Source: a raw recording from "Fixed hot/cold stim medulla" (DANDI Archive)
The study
The authors image live larval zebrafish by two-photon microscopy while the water flowing past them is warmed and cooled, asking how neurons of the medulla represent hot and cold.

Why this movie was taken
It is one of many optical planes recorded one after another, each during its own run of the same roughly 18 min temperature sequence. This is fish 85, 6 days old, nac -/-; Elavl3-H2B:GCaMP6s, plane index 8, aimed at the medulla (hindbrain); neighbouring regions may be included. The indicator sits in neuronal nuclei: each small spot is a nucleus, brighter when its neuron is active. One grey panel, 171 frames, 0-1068 s, each a 6.3 s average of 15 raw frames, so faster changes are blurred. Pixels 0.893 µm; 1.3 px smoothing; fixed contrast, gamma 0.75; no motion or bleaching correction. Speckle is photon noise; focus may drift; orientation may be rotated or mirrored. Approximate temperatures: 24.7 °C at start; 18.3 at 77 s; 25.4 at 104 s; 30.7 at 160 s; 28.7 at 195 s; 34 at 215-224 s; 31.8 at 320 s; about 18 at 411-497 s; 25 at 539-625 s; 32 at 660-733 s; 25.4 at 805 s; 18 at 920-970 s; 29 at 1005-1020 s; 25.2 at 1050 s; 30.2 at end.

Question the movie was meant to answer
Does nuclear calcium signal in this plane change with water temperature, and if so where, when and in which direction?

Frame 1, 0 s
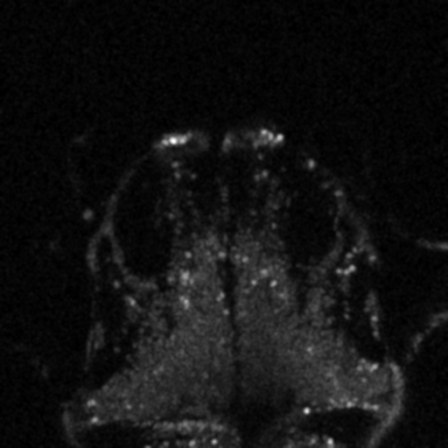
The subject is the hindbrain of a 6-day-old larval zebrafish, cut optically so that its two halves lie on either side of a dark midline. Densely packed, mostly dim neuronal nuclei fill each half. The tissue narrows toward the caudal end, and the dark ovals flanking the narrow part are nucleus-poor zones inside the hindbrain's outer rim, probably neuropil rather than ear. Smaller dark pockets containing scattered nuclei lie beside the broad wings; those cells could be lateral hindbrain neurons or cranial ganglion cells. Beyond the broad rostral end, a dark gap separates it from further nuclei that may belong to a neighbouring brain region.

In other work, trigeminal sensory neurons respond to heat [PMC12633415], and brainstem circuits help control thermal navigation [PMC12151342], with some hindbrain neurons following temperature level and others its rate of change. Spiking opens calcium channels, calcium reaches the nucleus, and H2B:GCaMP6s brightens, decaying over seconds. This run will cool and warm the fish repeatedly to see which nuclei follow.

Now, at about 24.7 °C, the tissue is at its pre-stimulus baseline. A few bright nuclei stand out in both halves, mainly in the narrower part of the medulla, with brighter clusters at its far tip and along the broad margin. These may be tonically active, but strong indicator expression would look the same. Only changes with temperature, the first being cooling to 18 °C, can separate the two.

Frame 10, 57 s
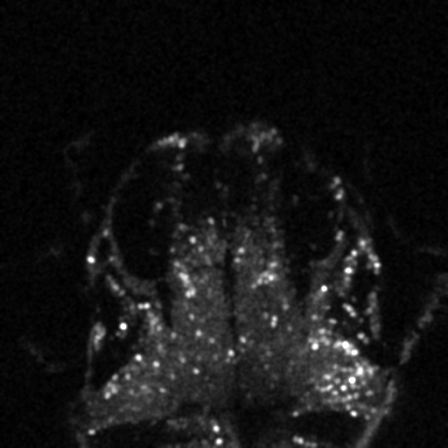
Cooling appears to be recruiting a distributed set of hindbrain neurons. A few nuclei in the outer wing of the broad end flicker early, then many brighten by 38 s, rise steeply by 50 s and are brighter still at 57 s, as the water heads from 24.6 to about 21 °C. The response is strongest in one wing and weaker in the other; a tilted optical plane could explain that asymmetry as well as lateralised activity could.

Nuclei in and around the dark pockets beside the wings rise with them, also from about 38 s. If these are cranial ganglion cells, sensory input is rising together with its central targets; if they are lateral hindbrain neurons, they belong to the same early central population. The medulla proper lags by some 20 s: paired clusters and scattered nuclei near the midline brighten too, while most neighbours stay dim, which argues against a general effect of temperature on the indicator.

The focal plane shifted between 0 and 13 s, so the dimming at the far tip is not reliable evidence of suppression. Cold drive is likely, but arousal or swimming could contribute; rewarming will test this.

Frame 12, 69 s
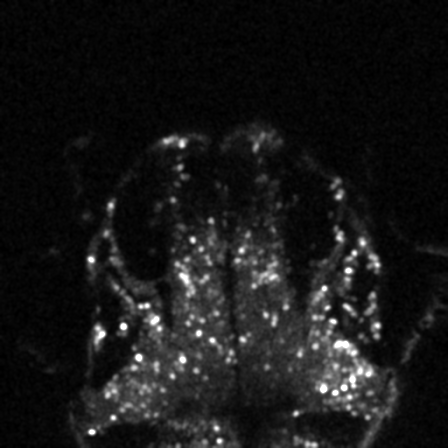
Cooling continues toward its 18 °C low at about 77 s, and the active population is still widening. In the medulla, nuclei that were faint at 57 s, including several between the midline and the weaker wing, are brighter at 63 s and brighter or sustained at 69 s. More neurons join medial to one of the paired clusters. The weaker wing gains active nuclei too, so the earlier asymmetry is narrowing and looks less like a strictly one-sided response. The nuclei in the lateral pockets beside both wings also brighten, so whatever drives this early group is still building.

The stronger wing is no longer simply rising: some nuclei climb sharply while a few neighbours, and one near the midline, fade. The faders might adapt or track cooling rate, and the late risers might track absolute cold or integrate input. Slow nuclear calcium could also delay them, and a slight focal drift, suggested by changes in the skin outline, could swap some nuclei in and out. Rewarming should help separate these.

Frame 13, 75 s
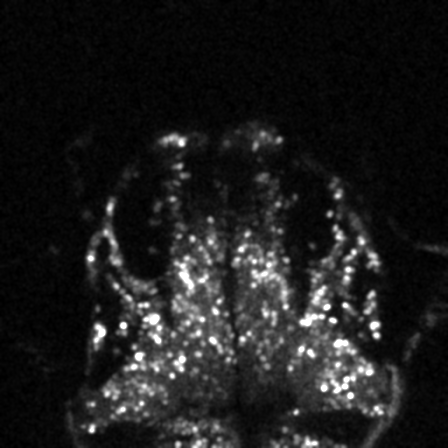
The hindbrain response abruptly becomes widespread as the water nears its 18 °C low. Within one 6 s step, many previously faint nuclei light up along both halves of the medulla, from roughly 38 to 62 distinctly bright ones. The paired clusters thicken, one gaining a curved row of active nuclei along its lateral side, and groups where the medulla meets both wings brighten. Nuclei beyond the broad end also rise, so recruitment may extend past the medulla.

The stronger wing itself changes less, with gains and losses among its nuclei. Most lateral-pocket nuclei on both sides brighten in the same step, so stronger upstream drive could contribute to the central jump. A cold threshold or recurrent excitation could also recruit these neurons together, and so could a swim or arousal bout, since this region contains motor-related circuits.

Skin and outer-rim outlines also change, so a movement-related focal shift probably brings in some of the newly visible nuclei. However, many landmark nuclei stay in place while their neighbours brighten, favouring real activity for at least part of the rise. A brief decay would favour a bout; persistence through the cold would favour temperature coding.

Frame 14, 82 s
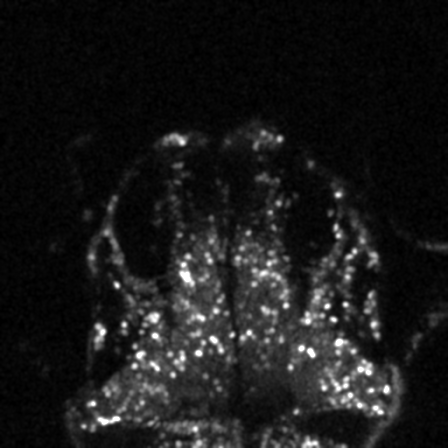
The widespread central burst is already subsiding as the water passes its low point and begins to rewarm. Many nuclei recruited at 75 s dim along both halves of the medulla. The curved lateral row fades but remains visible, and the group where the medulla meets the stronger wing falls sharply, as do most lateral-pocket nuclei. The bright core of the opposite medullary cluster and a pair of nuclei at the base of the stronger wing stay bright, so the decline is selective.

Such rapid fading fits a brief swim or arousal bout, or cells driven by active cooling. It argues against most of the burst being sustained cold coding, but my earlier decay test is weaker than I stated because the cold itself was brief.

Some nuclei near the midline and along the outer margins of both wings brighten instead. These could be late or warming-driven responses, but tissue borders beyond the broad end also change, so a focal shift may account for some gains and losses.

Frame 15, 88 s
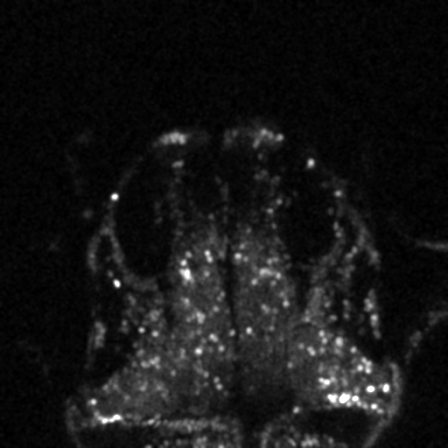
As rewarming continues, activity drains from most of the cold-recruited hindbrain while a small group in the stronger wing becomes more active. Nuclei dim through both halves of the medulla and the weaker wing, and the curved lateral row shrinks to its brightest part. The lateral-pocket nuclei fade too, most clearly beside the stronger wing, so loss of cold drive probably contributes to the decline, alongside indicator decay after the burst. The opposite cluster's core stays bright, perhaps from sustained firing or slow calcium clearance.

Against this decline, a compact row of nuclei along the stronger wing's margin, facing the dark gap, brightens sharply. Similar brightening is not obvious in the weaker wing, where the margin was already bright. The row could respond to warming or to the end of cooling, or be active around a movement. Isolated cells on the hindbrain's outer rim also light up on both sides; their identity is unclear.

Tissue texture at the stronger wing's base changes, so a small focal shift may exaggerate some differences, but gains and losses within one wing favour selective activity.

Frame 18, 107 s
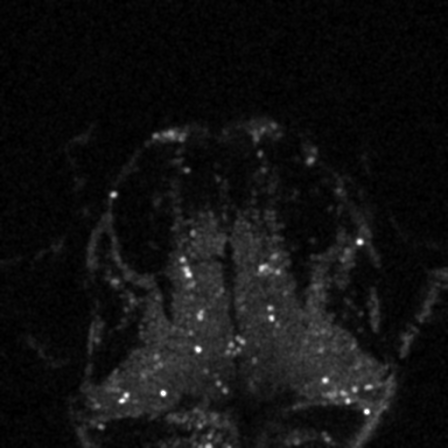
Return to about 25 °C largely switches off the cold-recruited population. Scattered nuclei in both wings and along both medullary halves dim steeply by 94 s and keep fading, leaving faint, even tissue. The lateral-pocket nuclei fade as well, so declining cold input is a likely cause, with indicator decay smoothing the fall. This reversal supports cold drive for much of the earlier recruitment, though a bout ending would add to it.

The stronger wing's marginal row stays bright until 94 s, then drops sharply by 101 s while the water is still warming. That argues against coding of warmth level and favours a transient response around the cold-to-warm reversal, or a brief bout.

A few neurons go the other way: a nucleus on each side of the midline, at matching positions, stands out by 101 s, and a small midline cluster emerges. These could be warming-responsive, but tissue borders change, mostly by 107 s, so focal drift may contribute. Some nuclei in the paired clusters stay bright, perhaps tonically active.

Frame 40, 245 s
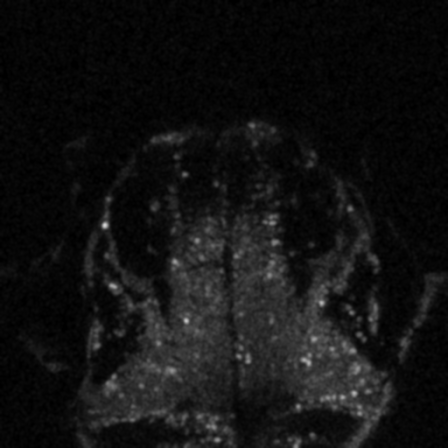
Heating recruits the central medulla twice, each time briefly. The hindbrain stays quiet at 24-28 °C, with the small midline cluster brightest at 151 s. Then, as the water nears 30 °C, both medullary halves light up at 157-163 s, about 5 to 28 bright nuclei, with an elongated streak in one half and nuclei at the wing bases. Most fade by 170 s although the water stays near 31 °C, and little remains when it has cooled to 28.7 °C.

Reheating repeats the response: the medulla and the same streak brighten abruptly by 207 s, near 31.7 °C, and the wing bases join by 220 s, most densely in one. The central group collapses by 232 s with the water still near 34 °C. Two brief responses to heating past about 30 °C favour heating-rate coding, or a heat threshold followed by adaptation, over heat-level coding; heat-evoked swimming could also do this.

By 245 s some nuclei in that wing and along its margin stay active, as do lateral-pocket nuclei beside it, so these may better follow heat level.

Part of the midline cluster persists through the lull. Focus shifted around 107-119, 170 and 207 s, so individual gains and losses are uncertain.

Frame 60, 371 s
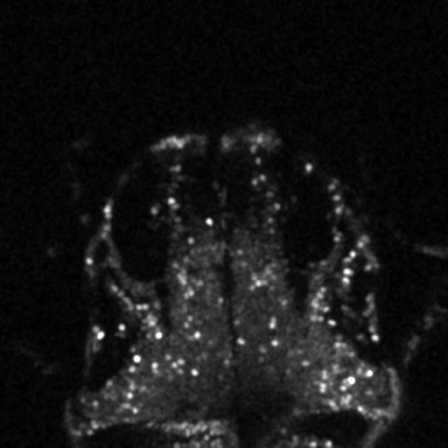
Renewed cooling recruits a broad hindbrain population, well before the water is cold. During the slow drift from 34 to 31.8 °C, the central medulla stays modestly active, with a brief rise at 283 s that mostly fades by 308 s without any temperature step to explain it. Once cooling begins, scattered nuclei in both medullary halves and wings brighten by 352 s, then many more by 371 s, along with nuclei on the hindbrain's outer rim, in the lateral pockets and at the wing bases.

By interpolation the water is only about 27 °C at 352 s and 24 °C at 371 s, close to the temperature at which this tissue began quiet. Falling temperature or contrast with recent heat therefore explains the onset better than absolute cold, though arousal could add to it.

The stronger wing's marginal row stays bright through the warm period, so heat-level coding, which I argued against at 107 s, is again possible. The midline cluster is also visible in the warm water and fades as cooling starts. Changed tissue borders show a slow focal shift by 371 s, but the 352 s rise precedes most of it.

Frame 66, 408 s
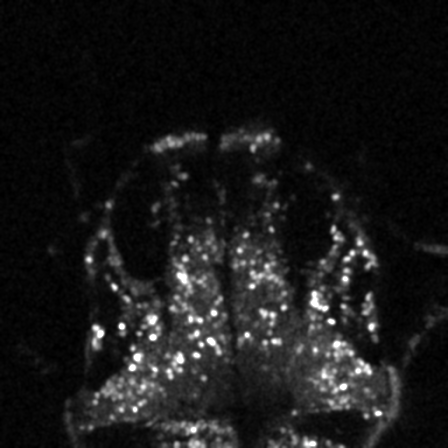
The cooling response builds into broad recruitment, second so far only to the 75 s burst, spreading from the wings into the central medulla as the water falls from about 24 to 18.5 °C (interpolated). Several nuclei in the stronger wing surge at 377 s. The medullary halves then fill in, mostly from 390 s, below about 21 °C, including nuclei flanking the midline, the paired clusters and the curved row lateral to one of them.

The wings reach half their rise some 30 s before the medulla. The same wing-then-medulla order, about 20 s apart, occurred in the first cooling, which supports temperature drive for that climb. The growth here is steadier, however, so a bout may still have added the one-step jump at 75 s. Falling temperature may have started the response, but the later recruits could need absolute cold or accumulated input; the coming hold near 18 °C should tell.

Lateral-pocket nuclei rise with the wings and stay active. The weaker wing largely catches up, so the response is bilateral. The stronger wing's marginal row fades, consistent with loss of heat drive, but both wing margins change, so focal drift may contribute.

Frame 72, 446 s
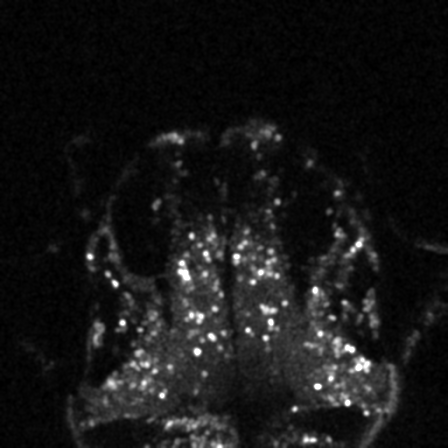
Holding the water near 18 °C splits the cold-recruited hindbrain population into fading and persisting neurons. From about 421 s, many nuclei dim at the wing bases and along both medullary halves, and the curved lateral row thins. The lateral-pocket nuclei weaken on both sides, in parallel with the rest, so adaptation may already occur at or near the sensory input. Because the fade comes after cooling stops, these neurons probably follow falling temperature or adapt to cold.

Others stay bright for over 30 s of hold: the opposite cluster's core, several paired nuclei deeper in the medulla and some wing nuclei. This outlasts typical nuclear calcium decay, so continued firing is likely, consistent with cold-level coding or tonic activity. A few neurons even rise late, including one beside the midline from about 427 s and one in a wing by 440 s, perhaps through slow integration.

Tissue outlines at the far tip and outer rim shift slowly too, so focal drift probably exaggerates some losses, but fading and sustained nuclei intermingle. Rewarming should separate cold-level from tonic activity.

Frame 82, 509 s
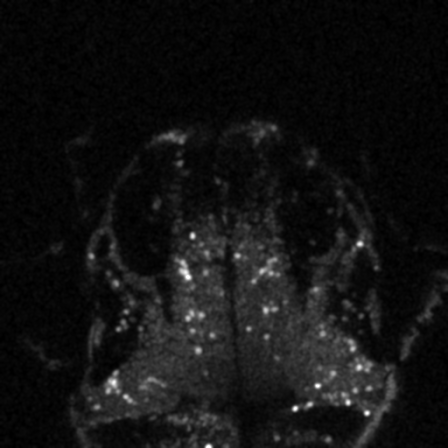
Prolonged cold no longer holds most of the recruited hindbrain population. Through the rest of the 18 °C hold, nuclei keep dimming in both wings and both medullary halves, most clearly by 477 s. Most of the loss precedes rewarming at about 497 s, so adaptation or falling-temperature coding explains it better than loss of cold. The late riser beside the midline also fades, which argues against sustained integration of cold there.

The opposite cluster's core and some deeper medullary nuclei remain visible through 509 s, when the water is probably near 20 °C. The core also stayed bright at 25 °C, so tonic activity looks likelier than cold-level coding.

The stronger wing's marginal row gains bright nuclei by 490 s, while still cold, weakening my heat-level reading. An outer group in the weaker wing also stands out from about 477 s. Tissue borders drift steadily through the hold, so a new focal plane may reveal some of these cells and exaggerate the losses. Lateral-pocket nuclei mostly dim, though several small ones persist.

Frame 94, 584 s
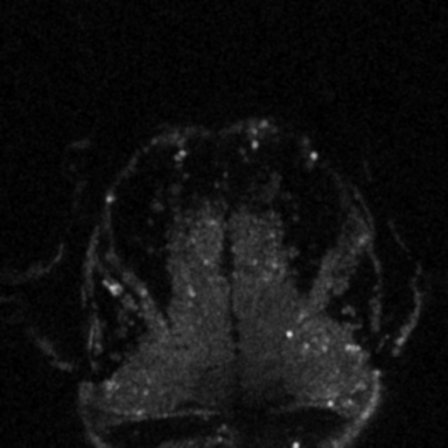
Rewarming to 25 °C largely silences the hindbrain, much as it did after the first cold pulse. Most remaining active nuclei in both wings and medullary halves fade between 509 and 547 s, leaving dim, even tissue. The stronger wing's marginal row drops steeply by 534 s, matching its earlier loss during warming and favouring activity around the cold-to-warm transition over heat-level coding.

The cores of both paired clusters fade more slowly, becoming faint by about 572 s, well into the 25 °C hold. I leaned toward tonic activity for the opposite core, but this loss weakens that. However, outer-rim and skin outlines change markedly from about 540 s and come to match those seen after the first rewarming, so the focal plane seems to drift along with temperature and may have left these cells.

A few neurons run against the trend. One nucleus in the stronger wing stays bright through 547 s, then disappears. Another, where the medulla meets that wing, is visible from 559 s, and several wing neighbours brighten by 584 s with temperature steady, so spontaneous or movement-related activity, or newly imaged cells, explain them better than thermal drive. A clump beside the weaker wing brightens too, with the same focal caveat.

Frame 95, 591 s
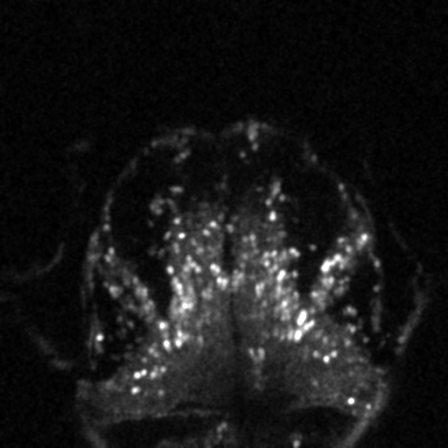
A large bilateral population of hindbrain nuclei lights up together while the water holds near 25 °C, so no temperature change explains it. Within one 6 s step, bright nuclei appear throughout the narrower part of both medullary halves, beside the midline, where the medulla meets both wings and along the outer rim. The broad centre and much of both wings, the first region to answer cold, stay comparatively quiet.

A spontaneous swim, struggle or arousal bout is the likeliest cause, because it could recruit both sides of the motor circuits at once. Such a bout remains a possible contributor to the one-step jump at 75 s. It is a weaker account of the heating bursts at 157 and 207 s, which repeated on warming.

The focal plane also moved: a forked midline structure appears, several nuclei look doubled or drawn out as if the fish shifted during the average, and the lone bright nucleus at the stronger wing's base is no longer distinct. Some nuclei are therefore newly imaged, and the preceding silence may partly reflect a different plane. Rapid fading without another shift would favour a bout.

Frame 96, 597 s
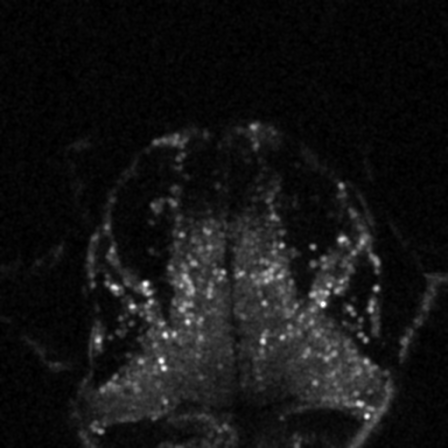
Much of the synchronous hindbrain activity changes within one 6 s step while the water stays near 25 °C, but the focal plane moves again, so this is not the clean test of a bout I wanted. The very bright cluster where the medulla meets one wing disappears, along with much of the row in that wing, and both medullary halves dim. Nuclear GCaMP6s usually decays over several seconds, so such complete losses probably mean that cells left the plane.

The forked midline structure vanishes and different nuclei appear in both wings and the lateral pockets, confirming a change of plane. About as many nuclei are bright as at 591 s, though more dimly, which suggests that the same event is now seen through different cells.

The paired displacements suggest that the fish moved, so a struggle with real motor-related firing is plausible. Moderately bright groups persist in both medullary halves and beside the midline, which could be residual calcium or ongoing activity.

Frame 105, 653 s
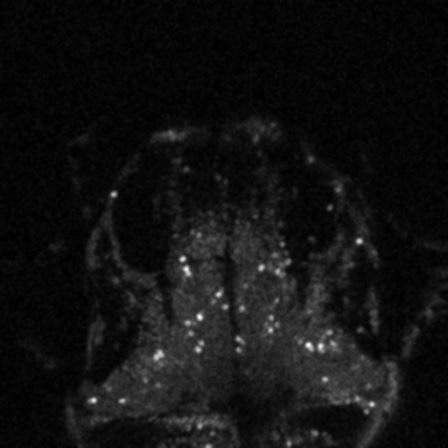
Renewed heating recruits a sparse, bilateral hindbrain population after the earlier synchronous activity dies away. With landmarks now stable, bright nuclei halve within one step to 603 s, and the paired clusters keep fading to 635 s. This supports real firing at 591-597 s followed by calcium clearance, even though the plane moved during the event.

One nucleus beside the midline is faintly visible at 616 s, before warming. By 635-641 s, at about 27-28 °C (interpolated), it brightens with close neighbours, and scattered nuclei rise in both medullary halves. At 647 s, near 30 °C, the medulla brightens abruptly with the same elongated streak seen at 157 and 207 s. By 653 s, near 31 °C, the paired clusters, midline cells and both wing bases contain bright nuclei amid quiet neighbours.

The two earlier heating responses also began near 30-32 °C, although those warmings were somewhat faster. A heat threshold thus fits the onset, and the brief course fits adaptation or rate sensitivity. The outer rim shifts and lateral-pocket nuclei beside the weaker wing disappear by 653 s, so a new plane may contribute to the final step. The coming 32 °C hold will help separate rate from level.

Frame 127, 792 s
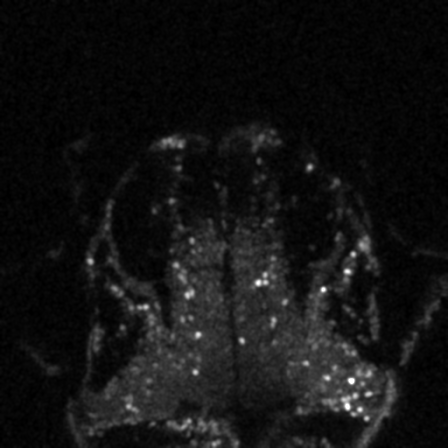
The medulla adapts to the warm hold, then cooling recruits hindbrain neurons again while the water is still warmer than at the start. The heating response peaks at 660-666 s as the water reaches 32 °C, and most of its nuclei dim by 678 s with the temperature held. The losses favour heating-rate coding or adaptation over sustained heat-level coding. The midline cluster instead stays visible through much of the hold, to about 735 s, and fades once cooling starts, as it did after the previous warm period, so a few neurons may follow warmth itself. Focal shifts around 685-697 s limit tracking of single cells.

Once cooling begins, a pair of nuclei in one medullary half brightens by 748 s and strengthens at 766 s, near 29 °C (interpolated). By 792 s, near 26.6 °C, the outer part of the stronger wing surges and nuclei in the opposite medullary half and on the outer rim brighten, as do lateral-pocket nuclei. Fairly stable landmarks support real activity, and this second early onset supports coding of falling temperature rather than absolute cold, with arousal still possible.

The stronger wing's marginal row, faint during the hold, also brightens as the water cools, so my 584 s cold-to-warm interpretation was too narrow; the row may contain mixed cell types.

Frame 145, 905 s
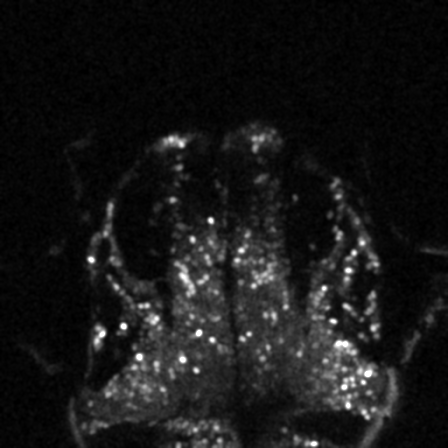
Cooling toward 18 °C recruits the hindbrain for the third time, in the same order: outer wing first, central medulla later. The earlier response holds to about 810 s, then ebbs just after cooling slows almost to a stop at 805 s, near 25 °C. By 829-848 s most of the medulla is quiet, although part of the stronger wing and its marginal row remains active. Activity that fades when the temperature merely stops falling supports coding of cooling rate, or rapid adaptation.

Once cooling resumes at 866 s, the stronger wing and lateral-pocket nuclei beside it revive by 873-886 s. By 905 s nuclei fill both medullary halves and the weaker wing, the curved lateral row thickens and pocket nuclei brighten on both sides.

Several neurons near the midline, bright at 792 s, fade and then reappear in place, so repeated activation explains them better than focal drift. Falling temperature could start the response, with colder water or accumulating input adding later recruits. The medulla also rises steeply in one step between 898 and 905 s, which makes the abrupt jump at 75 s look less exceptional, though arousal may amplify either.

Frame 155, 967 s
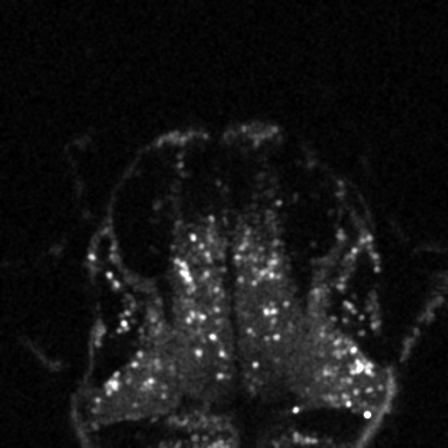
Cold-recruited hindbrain neurons peak as the water reaches 18 °C, then separate again into fading and persisting groups during the hold. By 917-924 s both medullary halves, both wings and the lateral pockets are densely active. From 936 s many nuclei dim, most steeply where the medulla meets the stronger wing, although the water stays cold. This repeats the second hold, strengthening falling-temperature coding or adaptation over cold-level coding for these cells.

The curved lateral row, small groups deeper in both halves and the outer stronger wing remain active at 967 s, probably through continued firing. The row thinned in the earlier hold, so its cells may carry a more sustained cold signal than I implied at 446 s.

A few nuclei near the broad end and along the stronger wing's margin emerge mainly from 936-949 s, possibly integrating cold. Outer-rim and far-tip outlines also change, so slow focal drift may reveal them and exaggerate the losses. The lateral-pocket nuclei weaken too, so adaptation is not confined to the medulla.

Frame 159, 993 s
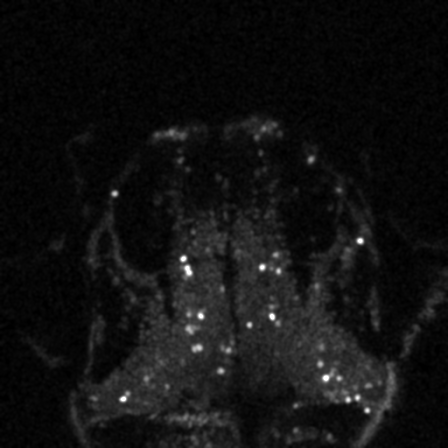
Rewarming from 18 to about 24 °C (interpolated) shuts down most of the cold-recruited hindbrain, while a few neurons switch on. Nuclei in both medullary halves and the outer stronger wing dim stepwise from 974 s, and the lateral-pocket nuclei nearly vanish by 986 s, consistent with cold drive ending and indicator calcium then clearing.

Against this loss, several nuclei in the inner part of the stronger wing brighten at 980-986 s. Some then fade, but one stays bright, as do nuclei along the margin. Single nuclei in the weaker wing and deeper in the medulla also stand out by 986 s and persist. Isolated cells light up on both sides of the outer rim, as in the first rewarming, so this repeat favours warming-evoked or reversal activity over a chance bout.

Cores of both paired clusters remain bright near 24 °C, weakening my 967 s suggestion of a sustained cold signal there; tonic firing or slow clearance is possible. A small shift around 980-986 s may exaggerate some changes.

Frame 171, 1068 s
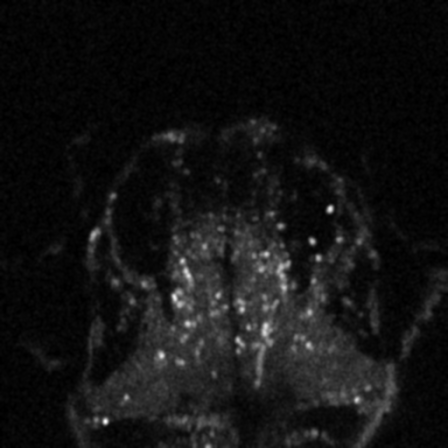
Two quick heating pulses recruit the central medulla, while a brief cooling between them recruits the stronger wing, so opposite temperature changes engage partly different neurons. At 1005 s, near 29 °C, clusters brighten in both medullary halves along with nuclei at the wing bases. Most fade by 1018 s with the water still about 29 °C, favouring heating-rate coding or adaptation over heat-level coding.

As the water cools, the medulla quiets by 1030 s. The stronger wing's nuclei then surge at 1043 s, near 26 °C (interpolated), with a few medullary ones, and subside by 1055 s, again fitting falling-temperature coding well above cold.

Reheating to about 30 °C strongly reactivates both medullary halves by 1068 s while the wings stay comparatively quiet. This is the fifth brief medullary response to heating, after 157, 207, 647 and 1005 s, each beginning near 29-32 °C, so heat drive is secure although heat-evoked swimming could contribute. An elongated streak in one half returns each time, perhaps tightly packed nuclei or indicator in a process. Tissue outlines differ clearly between the cooling and heating frames, so a plane that moves with temperature may exaggerate the contrast, and the recording ends before persistence can be tested.

